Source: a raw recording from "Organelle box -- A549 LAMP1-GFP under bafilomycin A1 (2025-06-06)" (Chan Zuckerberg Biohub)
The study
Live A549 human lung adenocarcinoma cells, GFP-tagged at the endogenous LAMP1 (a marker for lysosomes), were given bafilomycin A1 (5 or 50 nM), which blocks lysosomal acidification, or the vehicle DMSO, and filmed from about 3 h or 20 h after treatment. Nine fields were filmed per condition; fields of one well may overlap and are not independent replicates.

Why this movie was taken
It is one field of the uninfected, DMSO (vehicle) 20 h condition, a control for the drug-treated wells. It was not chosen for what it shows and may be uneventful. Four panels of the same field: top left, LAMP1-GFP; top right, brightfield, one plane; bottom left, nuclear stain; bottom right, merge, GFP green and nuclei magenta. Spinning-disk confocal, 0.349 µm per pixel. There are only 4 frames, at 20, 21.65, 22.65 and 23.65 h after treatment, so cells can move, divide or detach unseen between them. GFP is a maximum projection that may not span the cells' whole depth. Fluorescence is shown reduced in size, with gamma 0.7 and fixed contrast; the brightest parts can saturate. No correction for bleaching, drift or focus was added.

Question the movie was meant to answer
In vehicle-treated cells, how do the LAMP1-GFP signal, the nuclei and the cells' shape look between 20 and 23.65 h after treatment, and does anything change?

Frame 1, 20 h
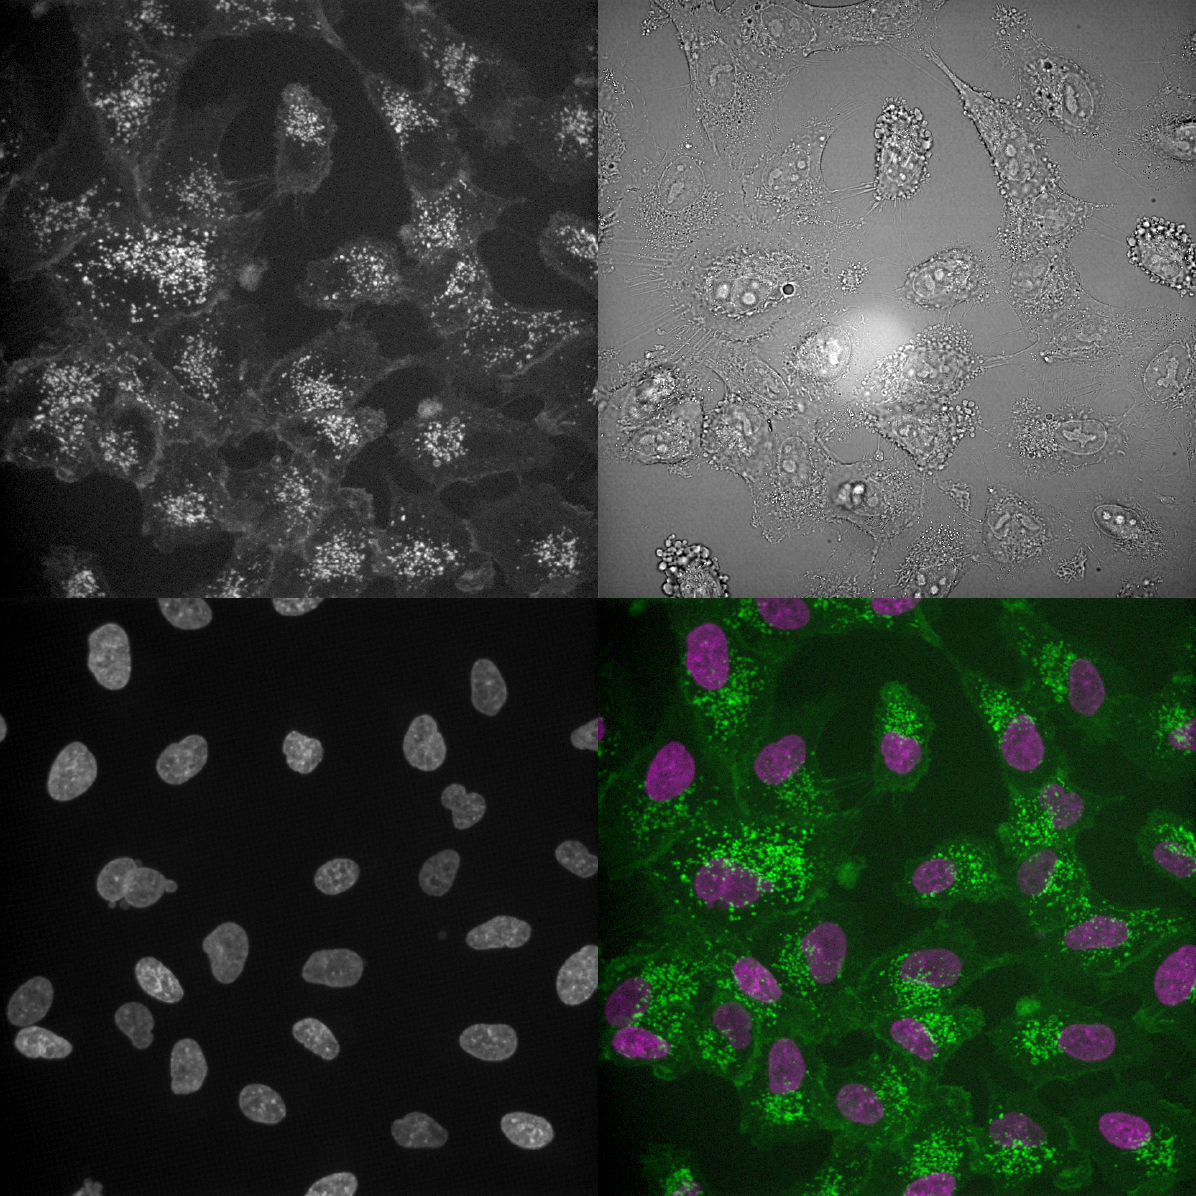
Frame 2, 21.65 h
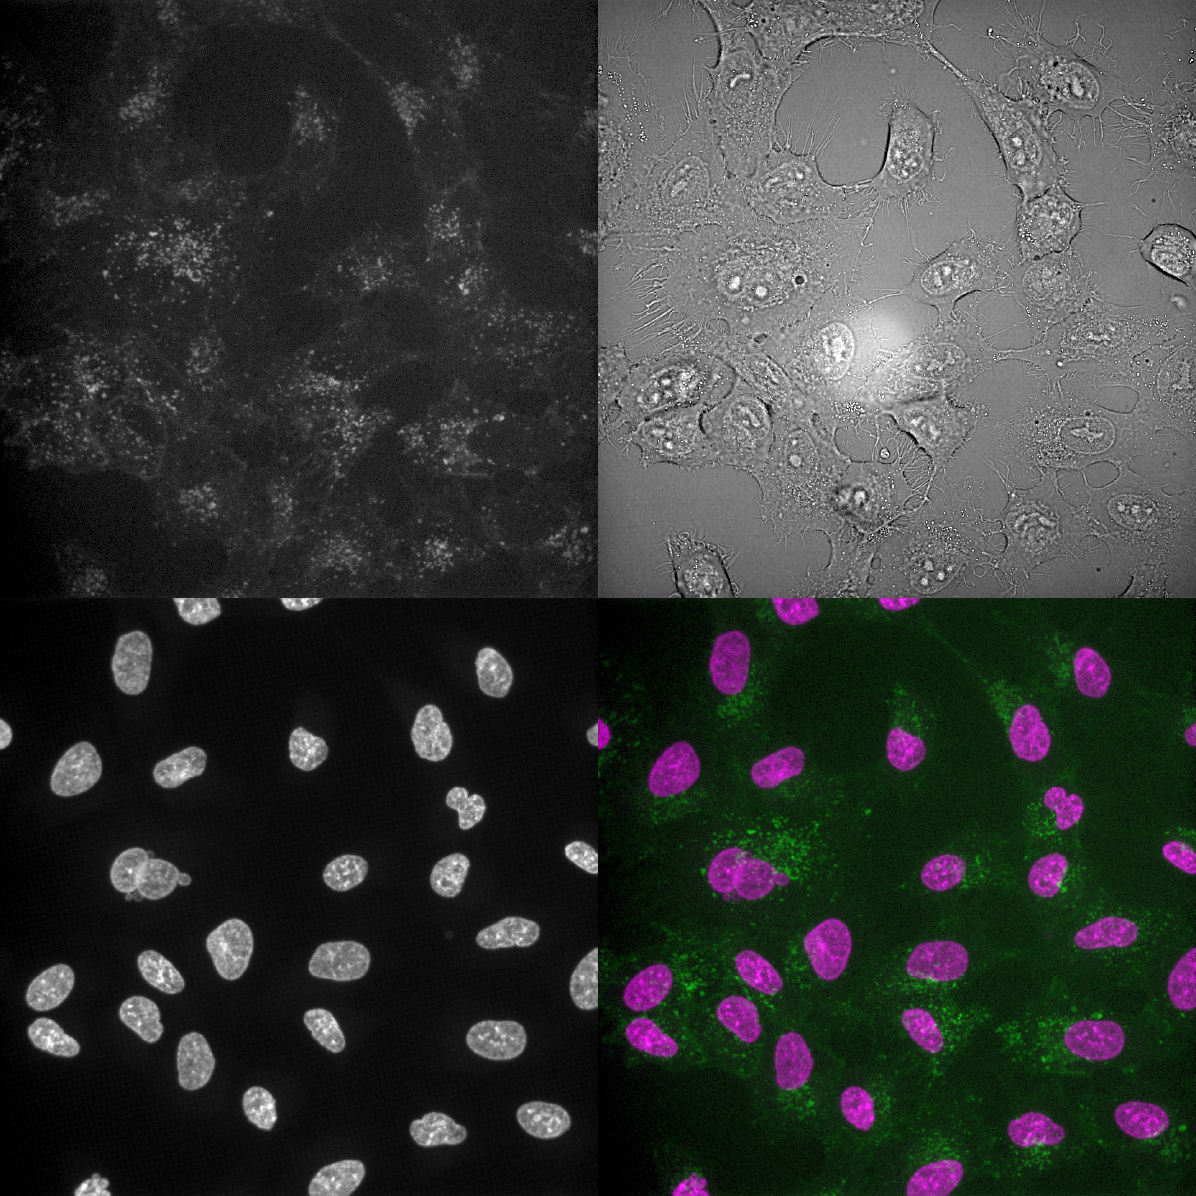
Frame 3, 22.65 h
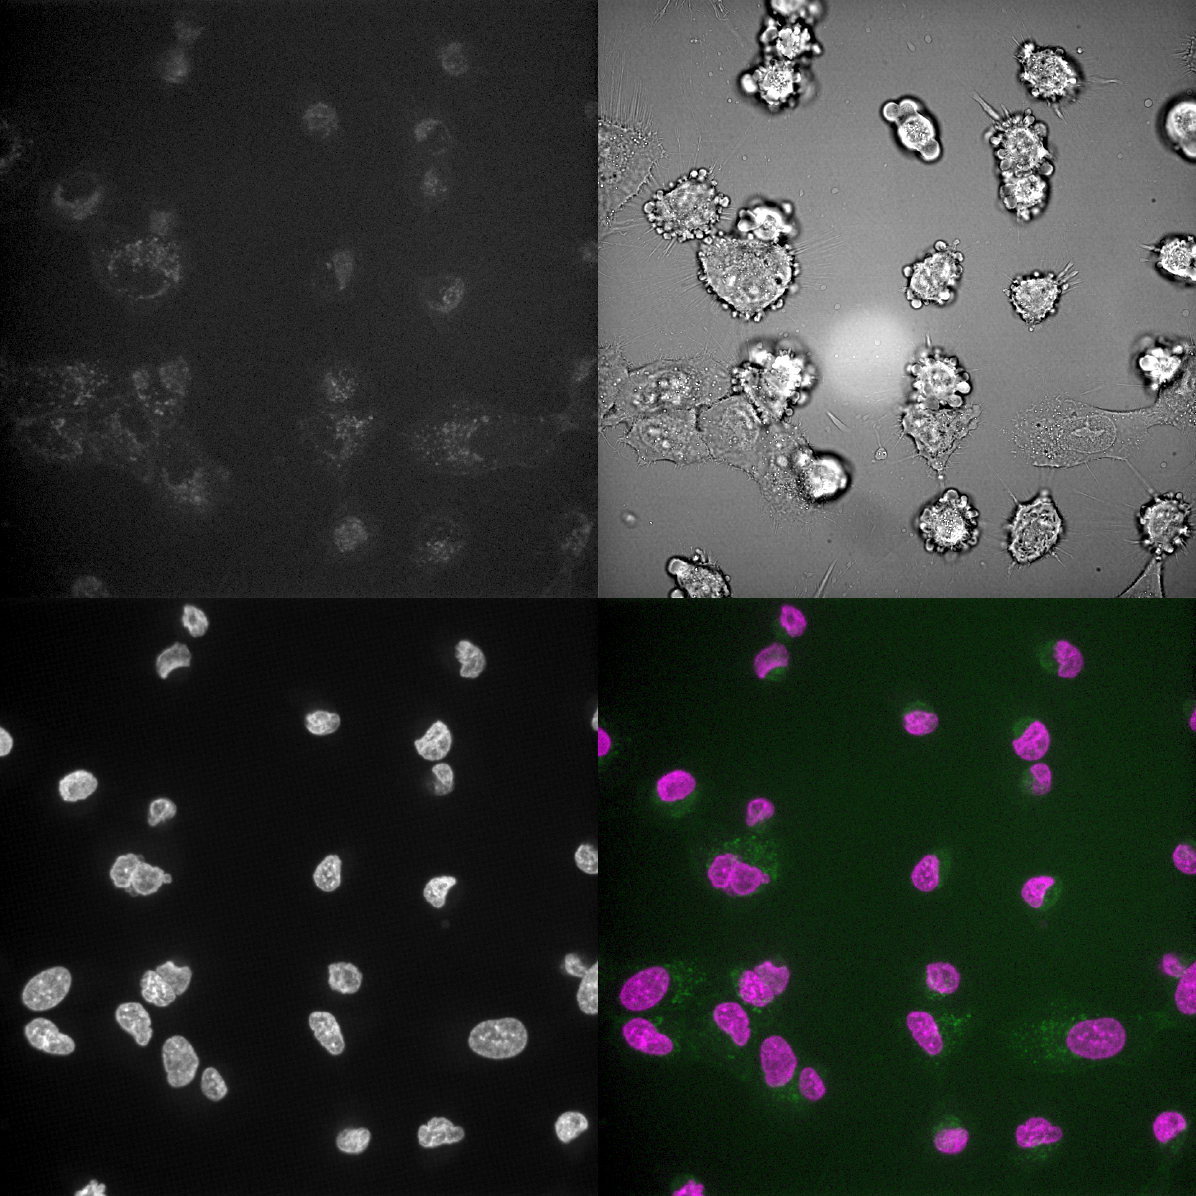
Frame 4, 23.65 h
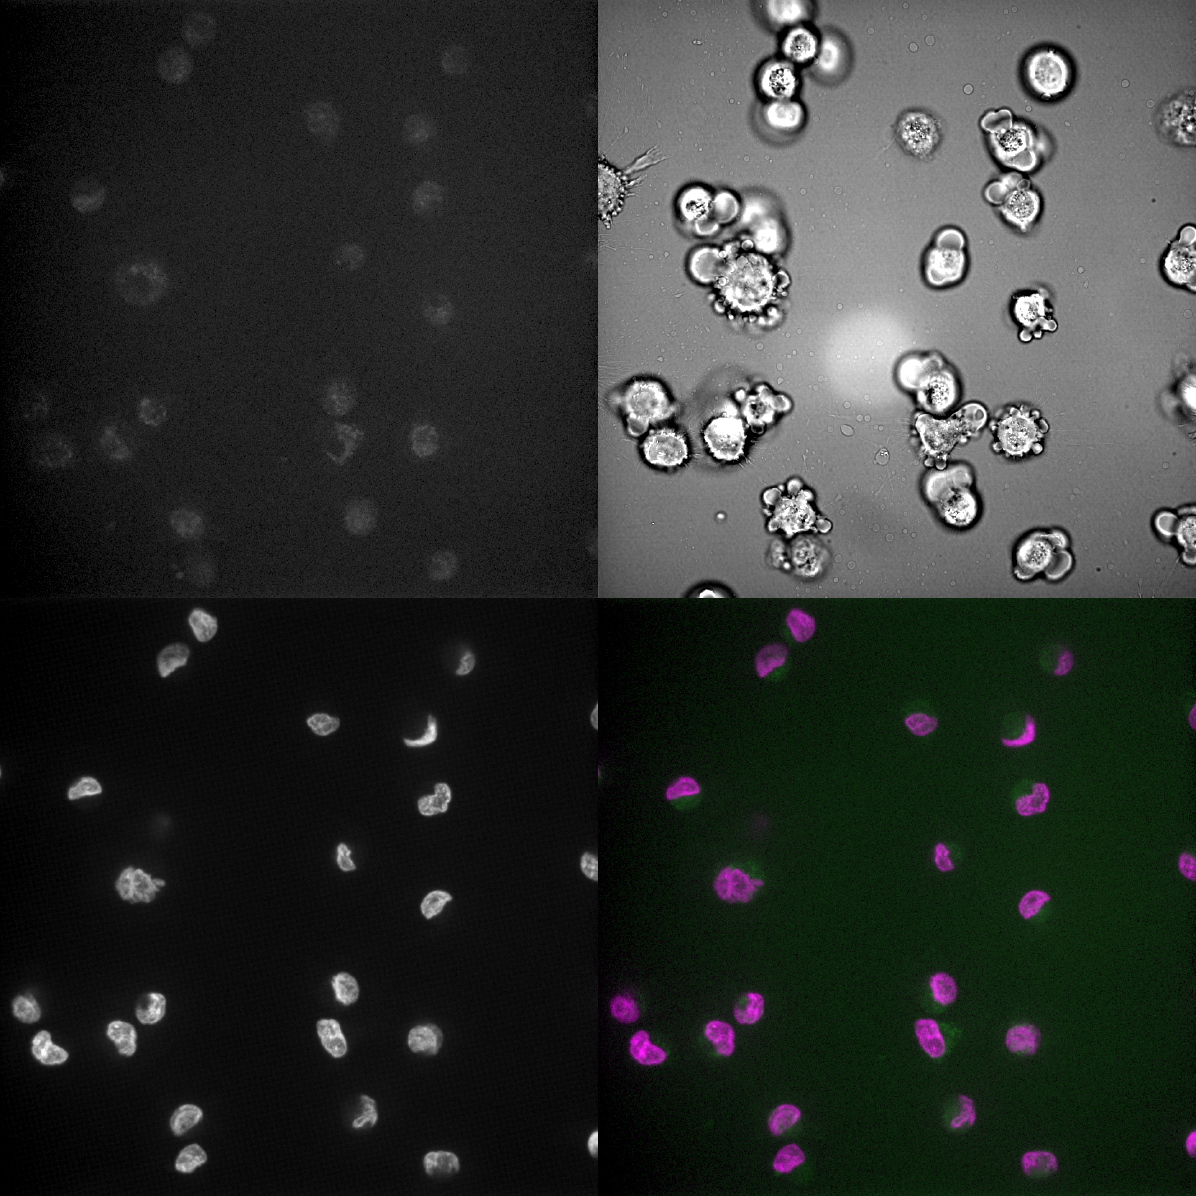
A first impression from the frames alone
LAMP1-GFP loss precedes the collapse and may predict which cells collapse. Seen: puncta dim sharply by 21.65 h while most cells are still flat, and at 22.65 h the flat lower-left group and flat right-hand cell still show faint discrete puncta. From the earlier notes: puncta contrast falls to about 40% here but to about 80% elsewhere in the well, and cells outside the shared area kept more GFP and mostly rounded later or not at all. Inference: bleaching may act as a built-in record of light dose. Real LAMP1 loss or GFP quenching is less likely but not excluded, and rounding itself affects the 22.65 h comparison.

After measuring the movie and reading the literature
In one well, faster-dimming cells collapsed first
In three fields of one untreated control well, cells whose lysosome tag dimmed most between the first two pictures usually rounded up sooner, probably because light exposure was uneven, but equally dim cells in three other fields did not round up, so dimming alone does not foretell collapse.

The decisive tests for cause could not be run: light dose and acquisition order are not recorded, there is no unexposed region, and no antibody staining. One available test went against the stronger claim. Among cells still unrounded at 22.65 h that had kept half or less of their GFP contrast, 20 of 25 in the collapsing fields rounded by the next frame, but 0 of 11 in a quieter field of the same well and in the DMSO 3 h and bafilomycin wells. GFP loss is therefore not a general predictor of collapse.

Within three collapsing fields of this one DMSO well, the first reader's observation holds. Main-movie GFP contrast fell to 43% by 21.65 h while cells were still spread, though many already had spiky edges. Cells that rounded early had lost more GFP beforehand: AUC 0.81 in main, 0.94 in 000001 and 0.94 in 000002. Of 51 unique cells, 35 of 35 below 0.60 retention rounded by 23.65 h, against 7 of 16 above it; the cut was chosen afterwards and scoring was not blind. The relation remains in cells with unshrunk nuclei or flat brightfield. In main alone it is modest, largely positional (-0.27 after removing x,y) and depends on the measure.

Uneven light is the best explanation, inferred and not shown. Main and 000001 share over half their area, retention steps up near main's edge, diffuse and punctate GFP seem to fall alike (rough), and surviving cells also dim. Against it, loss per pass was not resolved, doubling the exposure does not reproduce the size of the drop, the step was the best of 18 positions and some cells lie on its wrong side. Collapse is also strongly clustered among neighbours, so another local stress remains possible. True LAMP1 loss is less likely but untested.

The raw data were seen as maximum projections that may miss part of the cell depth, at reduced size, in four frames. Saturation cannot create the fall. Projection could contribute, especially after rounding, but it does not readily explain losses in cells that stay flat. Hourly frames hide the exact order of the first shape change and the dimming.

There is no source paper, and the record does not mention collapse. Bleaching is a long-used, imperfect proxy for phototoxicity; the nearest paper opened is PhotoFiTT (PMC12738901), and PMC10912813 warns that bleaching and damage can occur independently. What is left as new is a per-cell example in an archived control. Its use is mainly a warning: this DMSO well is not a clean baseline for bafilomycin.

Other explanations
R1. Another local stress that spreads between neighbours or follows a gradient, GFP loss a passenger: 17%. FOR: collapse is neighbour-correlated (rho 0.62 mosaic, 0.75 in 000002); in main the relation mostly goes once x,y are removed; equal dimming elsewhere is not followed by collapse. AGAINST: own GFP loss still predicts after allowing for neighbours' class (-0.52, -0.72).
R2. Early injury causes true LAMP1 loss, quenching or redistribution: 9%. FOR: residual prediction beyond position; puncta look more dispersed in some cells at frame 2. AGAINST: diffuse and punctate GFP fall alike (rough); flat cells dim too; 60% loss in 1.65 h by ordinary turnover is implausible (general knowledge). Not tested without antibody.
R3. Shape, focus, projection or measuring bias: 6%. FOR: brightfield texture at frame 2 already relates to collapse in 000002 (rho 0.50, p=0.028); dimmer starting cells collapse more in 000001 (-0.46) and 000002 (-0.65) though not in main (-0.02); a maximum projection that misses part of the cell depth could lower GFP. AGAINST: holds in unshrunk nuclei and flat cells, and duplicate fields agree. Saturation is 0.018% of pixels at frame 1 and none later, so it cannot create the fall; black clipping affects the left edge.
Related, cause or result unknown: nuclear stain rises about 2-fold by frame 2 in collapsing fields (1.97, 2.00, 2.17) but 1.15 in 002002, 1.35 in DMSO 3 h and 1.02 in bafilomycin. Within fields it does not relate significantly to GFP loss, but relates to collapse in 000001 (rho 0.48, p=0.028), not main or 000002.

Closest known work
Nearest opened: PMC12738901 (PhotoFiTT; passages read): photobleaching has historically been a proxy reporter of phototoxicity and is now less reliable; near-UV is most harmful. Same idea; differs in using label-free mitotic timing, cell size and activity. What is left as new: a per-cell count of early GFP loss against later collapse in an archived control well.
PMC11567556 (passages): bleaching is a widely known indicator of excess light; high dose bleached dye and damaged enteroids, low dose changed genes without bleaching. Group level, other tissue and dye.
PMC10912813 (passages): bleaching and photodamage are related but distinct and can occur independently; agrees with the unequal fates at equal GFP loss here.
PMC11180605 (passages): near-infrared co-illumination cut both GFP bleaching and phototoxicity; an intervention rather than a prediction.
PMC8718804 (passages): blue light on GFP-expressing PC3 cells, motility readout.
PMC11468280 (passages): Hoechst and its excitation light; cannot recommend the method above 4x. Relevant only if the unnamed nuclear dye here is similar.
PMC12688037 (opening only): photosensitiser product as implicit dosimetry in photodynamic therapy; similar concept, therapeutic dye.

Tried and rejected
Within-time-point bleaching between overlapping fields: the 25% deficit in 000001 is mostly vignetting; 6-9% remains at matched vignetting, not resolved. Automatic matching of 000002 and 002002 to main, and global drift between frames in most movies: no reliable match. Nuclear-stain gain as second dosimeter: differs between fields, weak within them. Starting brightness: no relation in main, a relation in 000001 and 000002, kept as a caution. A pooled AUC of 0.94 over the whole well is not relied on, because all 002002 cells were set to flat without scoring each. A universal GFP-loss threshold: rejected.

